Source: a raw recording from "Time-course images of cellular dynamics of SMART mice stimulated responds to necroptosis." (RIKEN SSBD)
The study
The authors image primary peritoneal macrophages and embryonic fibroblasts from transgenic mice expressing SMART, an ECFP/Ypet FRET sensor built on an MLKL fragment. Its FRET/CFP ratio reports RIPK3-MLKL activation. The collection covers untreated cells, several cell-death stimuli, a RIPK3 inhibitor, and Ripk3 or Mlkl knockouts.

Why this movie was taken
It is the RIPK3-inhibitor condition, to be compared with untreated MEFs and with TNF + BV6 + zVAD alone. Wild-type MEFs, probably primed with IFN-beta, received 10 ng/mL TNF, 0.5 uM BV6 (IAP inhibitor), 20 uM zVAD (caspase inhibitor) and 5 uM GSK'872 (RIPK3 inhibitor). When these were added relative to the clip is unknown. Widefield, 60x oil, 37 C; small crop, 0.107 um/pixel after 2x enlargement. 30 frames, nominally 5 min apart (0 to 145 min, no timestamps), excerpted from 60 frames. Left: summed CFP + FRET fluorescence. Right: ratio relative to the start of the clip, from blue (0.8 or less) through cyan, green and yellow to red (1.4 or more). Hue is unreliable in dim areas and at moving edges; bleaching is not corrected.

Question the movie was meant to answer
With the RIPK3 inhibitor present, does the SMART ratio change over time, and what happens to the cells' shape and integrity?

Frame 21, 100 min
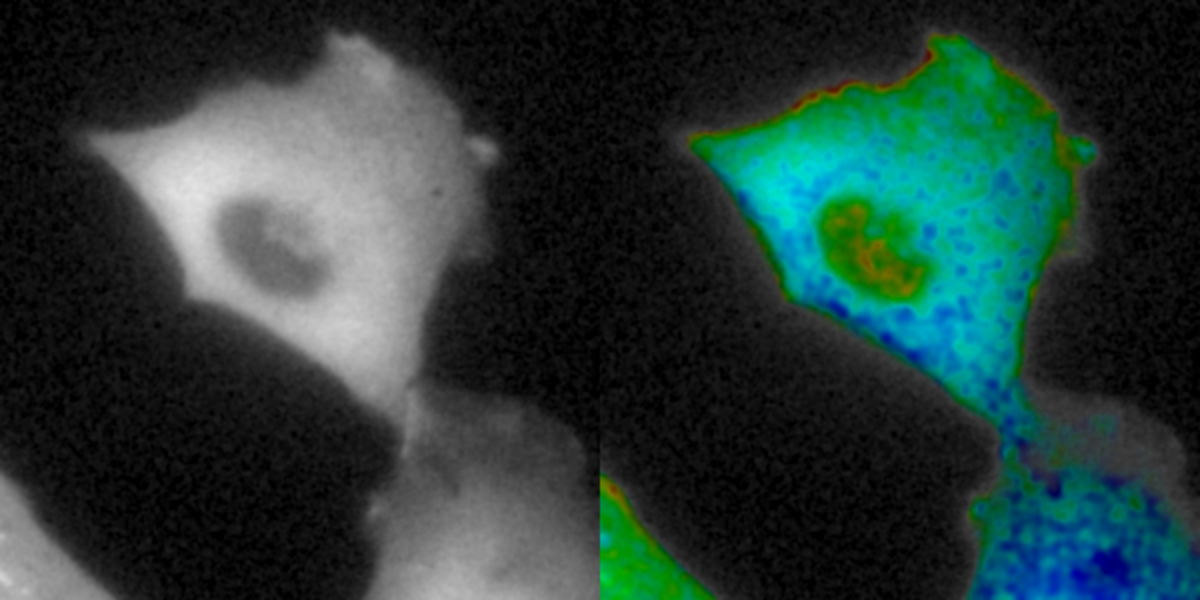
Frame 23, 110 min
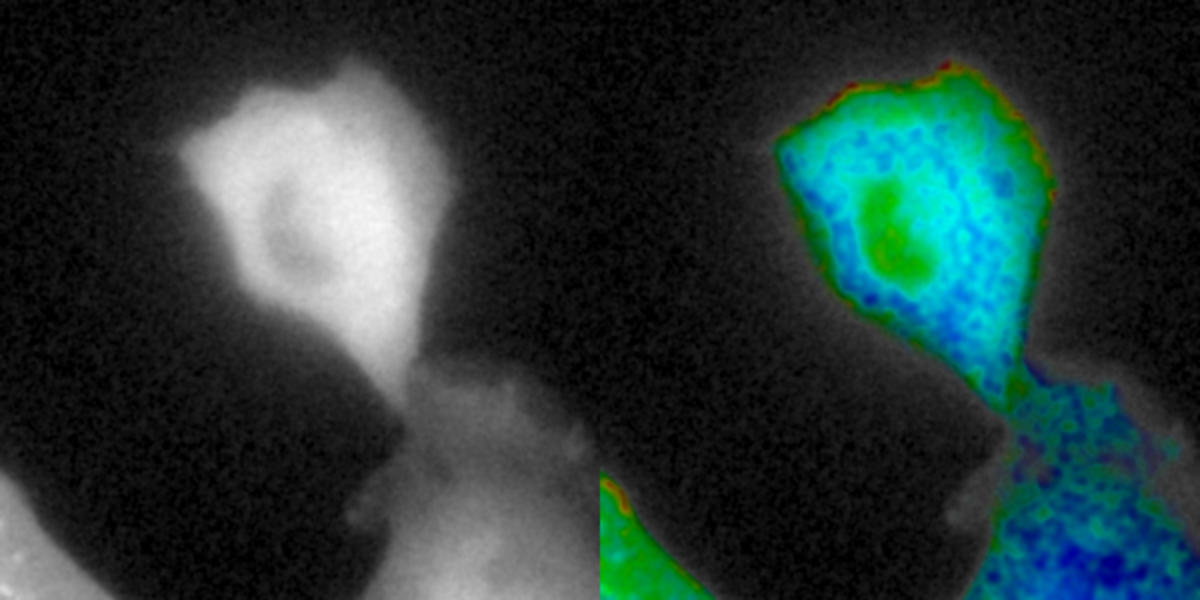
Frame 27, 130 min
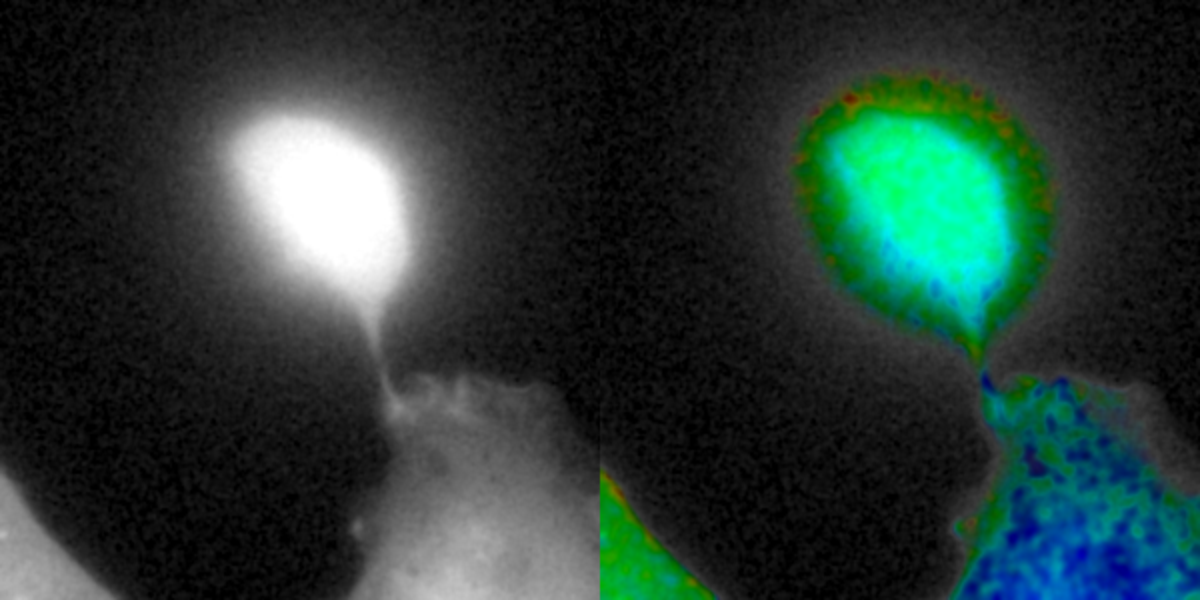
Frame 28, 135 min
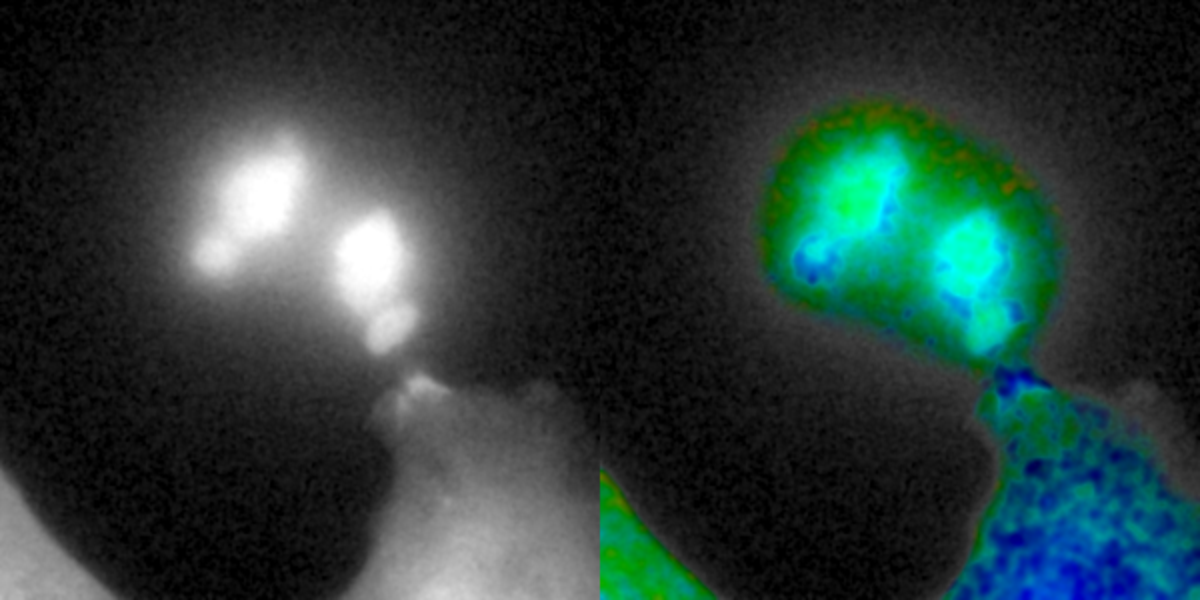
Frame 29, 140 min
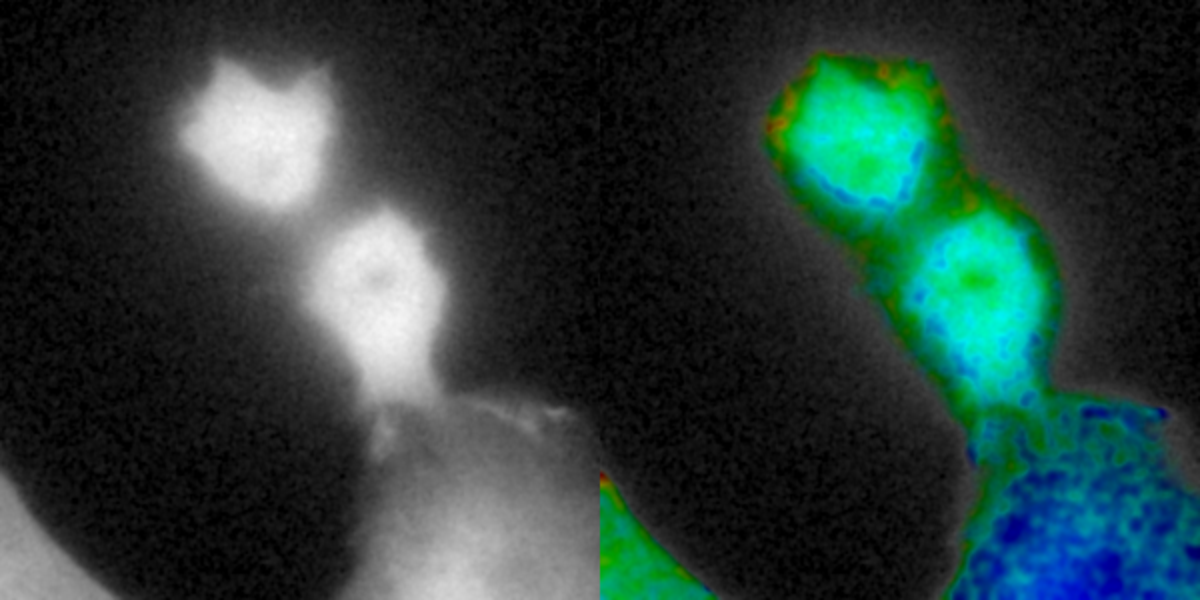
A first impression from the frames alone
Division follows the mother's corner-to-tail axis, and the daughters re-spread back toward her former anchor points. Seen: before rounding, the mother is stretched between a tapered corner and a tail on the neighbour. The fibre at the corner lasts to about 125 min and the tail thread to 130 min. The two bodies at 135 min lie roughly along this line. By 145 min the far daughter's pointed tip is, by eye, almost where the mother's tapered corner was at 100 min, and the near daughter has a foot where the tail met the neighbour. The far tip advances roughly 10 µm between 140 and 145 min, fast for a fibroblast edge. Established: in other cells, retraction fibres and residual integrin adhesions orient the spindle and guide post-mitotic spreading. Inference: adhesion memory appears to operate under TNF + BV6 + zVAD + GSK'872. The notes describe the fibres and the division but do not link them.

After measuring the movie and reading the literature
Newborn fibroblasts re-spread onto their mother's footprint
In the one dividing fibroblast filmed with the RIPK3 inhibitor, one daughter's tip came back to within about 2 micrometres of the mother's old corner and the pair re-covered roughly three quarters of her footprint within 10 minutes; such re-spreading is already known from other cultured cells.

First, what could not be tested. This is one division, in one of four movies; the other three contain none. No adhesion, membrane or spindle is labelled. Neither the cause of the behaviour nor any drug effect on it can be established.

What is seen: a fibroblast protected from necroptosis by GSK'872 rounds up, divides and re-spreads. A neighbour's edge stays within a few pixels, so drift does not explain the match. At 145 min the far daughter's tip is about 2 um from the mother's corner at 100 min. I added a control: rotate the daughter pair about its centre and ask how often any tip lands as close. In 13 of 15 settings only 0.3-3.1% of rotations do; in the other two the detector misses this blunt tip. The corner was chosen after the fact, so these fractions describe one pair. The tip advanced about 10 um in one nominal 5-min interval, 1.3-2.0 um/min depending on threshold, against at most 0.8 for the same edge in interphase. The tail thread lasts to 130 min, and the near daughter then stands across the tail site, though more widely than the mother did.

Several measurements go against the first reading. Alignment is loose: 37.5 deg for the corner-tail line, but 25-29, 53 and 46 deg for the daughters, and the mother's long axis is nearly the same line at one threshold, so shape is an equal rival. Area overlap, 86-89%, is barely above rotated pairs at 76-89%. About 26-29% of the footprint stays empty. Only two or three of five or six daughter tips match a mother tip. The "corner fibre lasting to 125 min" is a stub ending 10.4 um short of the corner, and a ridge filter that finds the tail thread finds at most borderline signal beyond it. Single-plane widefield and halo could hide a thin fibre; a skipped frame in this excerpt could inflate the speed, but not the final position.

The best account is ordinary post-mitotic re-spreading, probably guided by retained adhesions, which is inferred. The source paper, PMC9722793, uses the condition to show that GSK'872 abolishes the FRET rise; the passages read do not mention division. The nearest known result, PMC7614879, already describes and quantifies daughters re-spreading along retraction fibres into the mother's footprint; PMC10920918 and PMC4910015 supply adhesion and spindle mechanisms. What is left is one unlabelled example in drug-treated MEFs.

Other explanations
1. Division by cell shape or cortical memory: interphase axis at the higher threshold coincides with the corner-tail line, so it cannot be separated. Against: low elongation, and the rounding body passed through 60-71 deg. About 45% for the axis.
2. Geometry alone for the tip return: against, few rotations match; for, area overlap is hardly better than rotated pairs, no fibre spans the last 10 um, several tips match nothing, and neighbours at lower left and lower right leave free space chiefly to the left and top. About 25%.
3. An attractive substrate patch at the corner rather than memory left by the mother: cannot be excluded; about 10%.
4. Artefact: no drift on the static edge; halo changes the speed by about a third. The 5 min interval is nominal and the clip an excerpt, so a skipped frame could inflate the speed but not the final position. Single-plane widefield could hide a thin or out-of-focus fibre. Under 5% for the tip position.
5. Drug-specific behaviour: no comparison exists; under 5%.

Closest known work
PMC7614879 (opened): nearest. Daughters re-spread along retraction fibres to re-occupy the mother's footprint and fibres guide the spindle; Jaccard index in MCF10A, lost when Ras-V12 severs fibres. Same: footprint re-occupation within minutes. Different: epithelial cells, no necroptosis drugs, many cells.
PMC10920918 (opened): alphaVbeta5 sites anchoring mitotic retraction fibres become focal adhesions when daughters reach them. Same: return to anchor sites. Different: C2C12, labelled adhesions.
PMC4910015 (opened): edge retraction and fibre roots direct the spindle axis via caveolin-1/Gai1-LGN-NuMA. Different: mainly HeLa on patterns, molecular labels.
PMC7521479 (abstract only): cell-intrinsic cortical patterning also orients division along the interphase axis; supports rival 1.
Left as new: one unlabelled example in MEFs under TNF/BV6/zVAD/GSK'872, with no new mechanism. Two searches found no paper on this under these drugs, which is weak evidence of absence.

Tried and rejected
Phase correlation for drift (all zeros, uninformative) and block shift (passed its synthetic control but hit search limits because cells change shape); replaced by a static neighbour edge. Area overlap as proof of memory: rejected. All-tips match as proof of memory: inconsistent, p 0.008-0.25 in usable settings. First tip detector at threshold 60, cut-off 105 deg missed the blunt tip, so settings were swept and all 15 are reported. Corner fibre lasting to the original corner until 125 min: rejected. Replication: no other division.

